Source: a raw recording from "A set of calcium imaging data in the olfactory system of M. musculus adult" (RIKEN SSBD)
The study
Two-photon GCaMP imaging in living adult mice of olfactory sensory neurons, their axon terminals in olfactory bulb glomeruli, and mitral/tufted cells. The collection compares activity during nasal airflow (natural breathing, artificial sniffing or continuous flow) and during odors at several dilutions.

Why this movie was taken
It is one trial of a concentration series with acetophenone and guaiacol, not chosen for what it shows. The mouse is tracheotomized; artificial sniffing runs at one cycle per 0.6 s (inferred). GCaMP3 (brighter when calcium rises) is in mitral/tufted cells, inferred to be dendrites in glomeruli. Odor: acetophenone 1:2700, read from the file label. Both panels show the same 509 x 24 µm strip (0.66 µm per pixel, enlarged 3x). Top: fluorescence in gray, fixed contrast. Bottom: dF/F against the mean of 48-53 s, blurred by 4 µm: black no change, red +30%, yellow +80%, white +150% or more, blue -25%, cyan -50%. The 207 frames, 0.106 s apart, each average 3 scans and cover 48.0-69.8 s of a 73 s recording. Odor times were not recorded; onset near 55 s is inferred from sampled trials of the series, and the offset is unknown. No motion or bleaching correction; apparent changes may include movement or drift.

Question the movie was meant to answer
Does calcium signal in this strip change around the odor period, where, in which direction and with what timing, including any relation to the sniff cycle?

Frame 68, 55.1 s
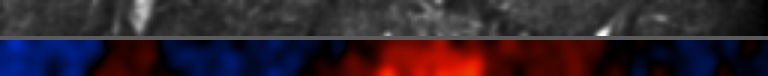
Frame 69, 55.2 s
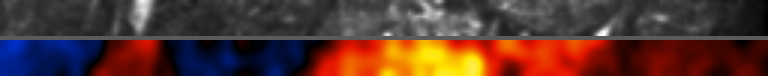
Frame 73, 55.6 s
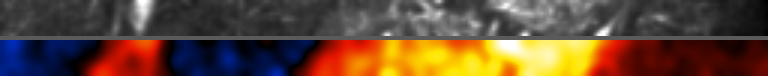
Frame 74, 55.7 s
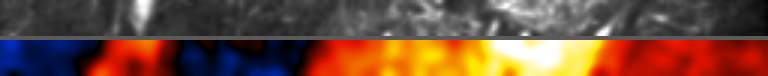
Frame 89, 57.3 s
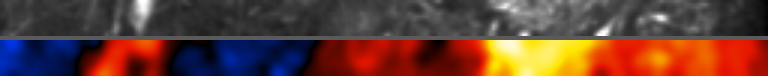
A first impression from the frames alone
Adjacent glomeruli share one onset but follow opposite courses: early burst and fade versus slow build and slow decline. Seen in frames: both zones first rise at 55.1 s. The middle one averages about 85% by 55.3-55.4 s and fades to about 15% by 57.3 s. Its neighbour keeps climbing while the middle falls, peaks near 135% at 56.4 s, and still reaches about 75% at 60.6 s. The boundary stays sharp, so spillover or a common change in odor delivery cannot explain both courses. Inference: the middle glomerulus may receive input that adapts quickly or is gated presynaptically, may be suppressed by its neighbour as that one builds, or may contain more tufted than mitral dendrites. The middle fades as the neighbour nears its maximum, which makes directed inhibition worth testing, but one trial cannot show cause.

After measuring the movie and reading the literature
One glomerulus fades after one sniff, neighbour persists
In 3 of 3 acetophenone trials from one mouse, a patch of mouse smell-circuit dendrites responded strongly to the first sniff and only weakly afterwards while the patch beside it kept responding; neither of 2 guaiacol trials showed this contrast, and the cause was not tested.

The test that would decide cause, imaging axon terminals or glutamate at this site or blocking inhibition, cannot be run on these movies. What follows is one mouse, one strip, one trial per dilution.

Seen: in acetophenone 1:2700 a middle mitral/tufted zone and the zone beside it leave baseline in the same frame. The middle peaks at 0.62-0.91 dF/F by 55.3-55.4 s and is near 0.2 by 57 s; the neighbour peaks at 1.40 at 56.4 s and is still 0.70 at 60 s. The contrast is present in 3 of 3 acetophenone trials and 0 of 2 guaiacol trials. Split into small segments, sniff-2/sniff-1 drive is below 0.5 in 16, 18 and 13 of 20 middle segments (0.4 s decay) and above 1 in 12 of 12 neighbour segments; without any decay model the middle's second-sniff rise is zero in all three trials while the neighbour still rises. Motion, clipping, bleed and averaging do not produce it.

Corrections: 'slow build' is not secure, because indicator nonlinearity alone could account for the neighbour's larger second-sniff drive (ratio 1.07 after correction). The middle's visible fade is about as slow as the off-decays, so it is mostly one sniff's response dying away. 'Opposite courses' holds for about one second.

Untested or inferred: cause. The same middle pixels lack the burst with guaiacol, so fixed cell composition is a poor explanation. The middle has spent 80-91% of its early drive by frame 72, when the neighbour has spent 32-36% (3 of 3), which counts against suppression by the neighbour's main rise. Two results count against a confident verdict: the neighbour is active from the start, and the middle's late level is about 0.2 with either odor, so guaiacol does not demonstrate an unsuppressed middle. I put odor- and glomerulus-specific drive, sensory or local, at about 60%, and directed suppression by this neighbour at about 15%.

The nearest paper I opened, PMC8059884, reports adapting and facilitating courses in different glomeruli of one field, odor-specific within a glomerulus, and closely matched between glutamate input and mitral/tufted calcium. PMC8474650 finds output adapting more than sensory input, so a bulb contribution stays open. The source paper, probably Iwata 2017, could not be read. New here is only a clean instance: a near one-sniff response to acetophenone over a nominal 27-fold dilution range beside a persistent neighbour.

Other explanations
1. Lateral suppression of the middle by this neighbour: about 15%. For: adjacency; neighbour active from the same frame; middle collapses while it continues; with a larger neighbour response (guaiacol) the middle is small. Against: 80-91% of the middle's early drive precedes the neighbour's main drive (3 of 3); no fade is seen in guaiacol despite first-sniff neighbour drive of 4.3-5.2 against 1.5-1.7 (0.6 s decay). Not excluded: fast suppression that blocks the guaiacol burst. In guaiacol the neighbour leads by only 0.04-0.09 s and in acetophenone it lags by 0.03-0.06 s, both under one frame; my earlier 0.2 s lead was a threshold effect. Scaling within acetophenone cannot be tested: the three trials are nearly identical.

2. Broad inhibition from the responding population or cortical feedback: about 15%. For: far-left patch falls to about -0.1 in acetophenone. Against: odor specificity; far smaller than the fade.

3. More tufted than mitral dendrites in the middle, alone: under 5%. Composition is fixed, yet 0 of 2 guaiacol trials show the collapse.

4. One glomerulus: under 5%. The boundary sits at x 485-488 in all five trials, and k-means separates the zones. Anatomy was not available. The middle may itself be two units.

5. Artefact: under 3%. Shifts are 0.85 px at most, no duplicate frames. Subtracting 5-10% of the neighbour as bleed lowers the middle's ratio further. Axial focus was not measured.

6. Odor ramp over the first sniffs: may add to the neighbour and far-right growth; cannot alone make the middle collapse.

7. Indicator nonlinearity: explains possibly all of the neighbour's sniff-2 increase (ratio 1.07 after correction), not the middle's loss.

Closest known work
Nearest opened paper: PMC8059884 (eNeuro 2021; passages). Glutamate on mitral/tufted dendrites shows facilitating, adapting and suppressive courses over successive inhalations, differing between glomeruli in one field for one odor and within one glomerulus between odors; adaptation indices of glutamate and mitral/tufted calcium correlate (r = 0.87 anesthetized, 0.90 awake). Same: the phenomenon and its odor specificity. Left as new: only this instance, a near one-sniff response to acetophenone next to a persistent zone, in 3 of 3 trials over a nominal 27-fold dilution, one mouse.

PMC8474650 (eNeuro 2021; passages opened): mitral/tufted output declines more than receptor-terminal input over repeated odor presentations; glomeruli differ. Same: uneven output adaptation. Differs: separate presentations seconds apart; favors a bulb contribution, so it counts against a purely sensory account.

PMC11908152 (preprint 2025; passages opened): heterogeneous mitral/tufted concentration responses, acetophenone included, modeled with inhibition; not within-trial time courses.

PMC8127944 (passages opened): plume imaging, mainly methods seen; not a match.

PMC6367436 (abstract only): strong lateral inhibition scarce, from few unorganized surrounding glomeruli; bears on rival 1.

PMC4585128 (abstract only): habituation after 30 s odor reflects reduced peripheral input.

PMC6666444 (peripheral adaptation in glomeruli): not available.

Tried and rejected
- Color panel for neighbour amplitude: clips at +150%; gray used for per-sniff drive.
- Single decay constant: replaced by 0.4, 0.6 and 0.8 s (0.8 s output cut off), then 0.4 and 0.6 s in gray, plus a model-free rise.
- My claim that the neighbour steps up on sniff 2: withdrawn as a firm claim after the square-root and model-free tests.
- My claim that the middle starts 0.2 s after the neighbour in guaiacol: corrected to 0.04-0.09 s, below one frame.
- My argument that guaiacol shows an unsuppressed middle: narrowed, because late levels match across odors.
- Could the display have produced it? Each frame averages 3 scans and the strip is blurred by 4 um. Further averaging over 3 or 5 frames leaves the peaks at 55.41 and 56.36 s; the excerpt includes baseline and post-odor time. The raw scans were not available, so latency differences below 0.1 s are untested.
- Scaling of fade with neighbour rise within acetophenone: uninformative, trials nearly identical.
- Exponential fits to guaiacol middle zones: unstable (e.g. 0.04 s), not used.
- First registration script failed, rerun.
- Searches for the source paper and Inagaki 2020 returned neither.

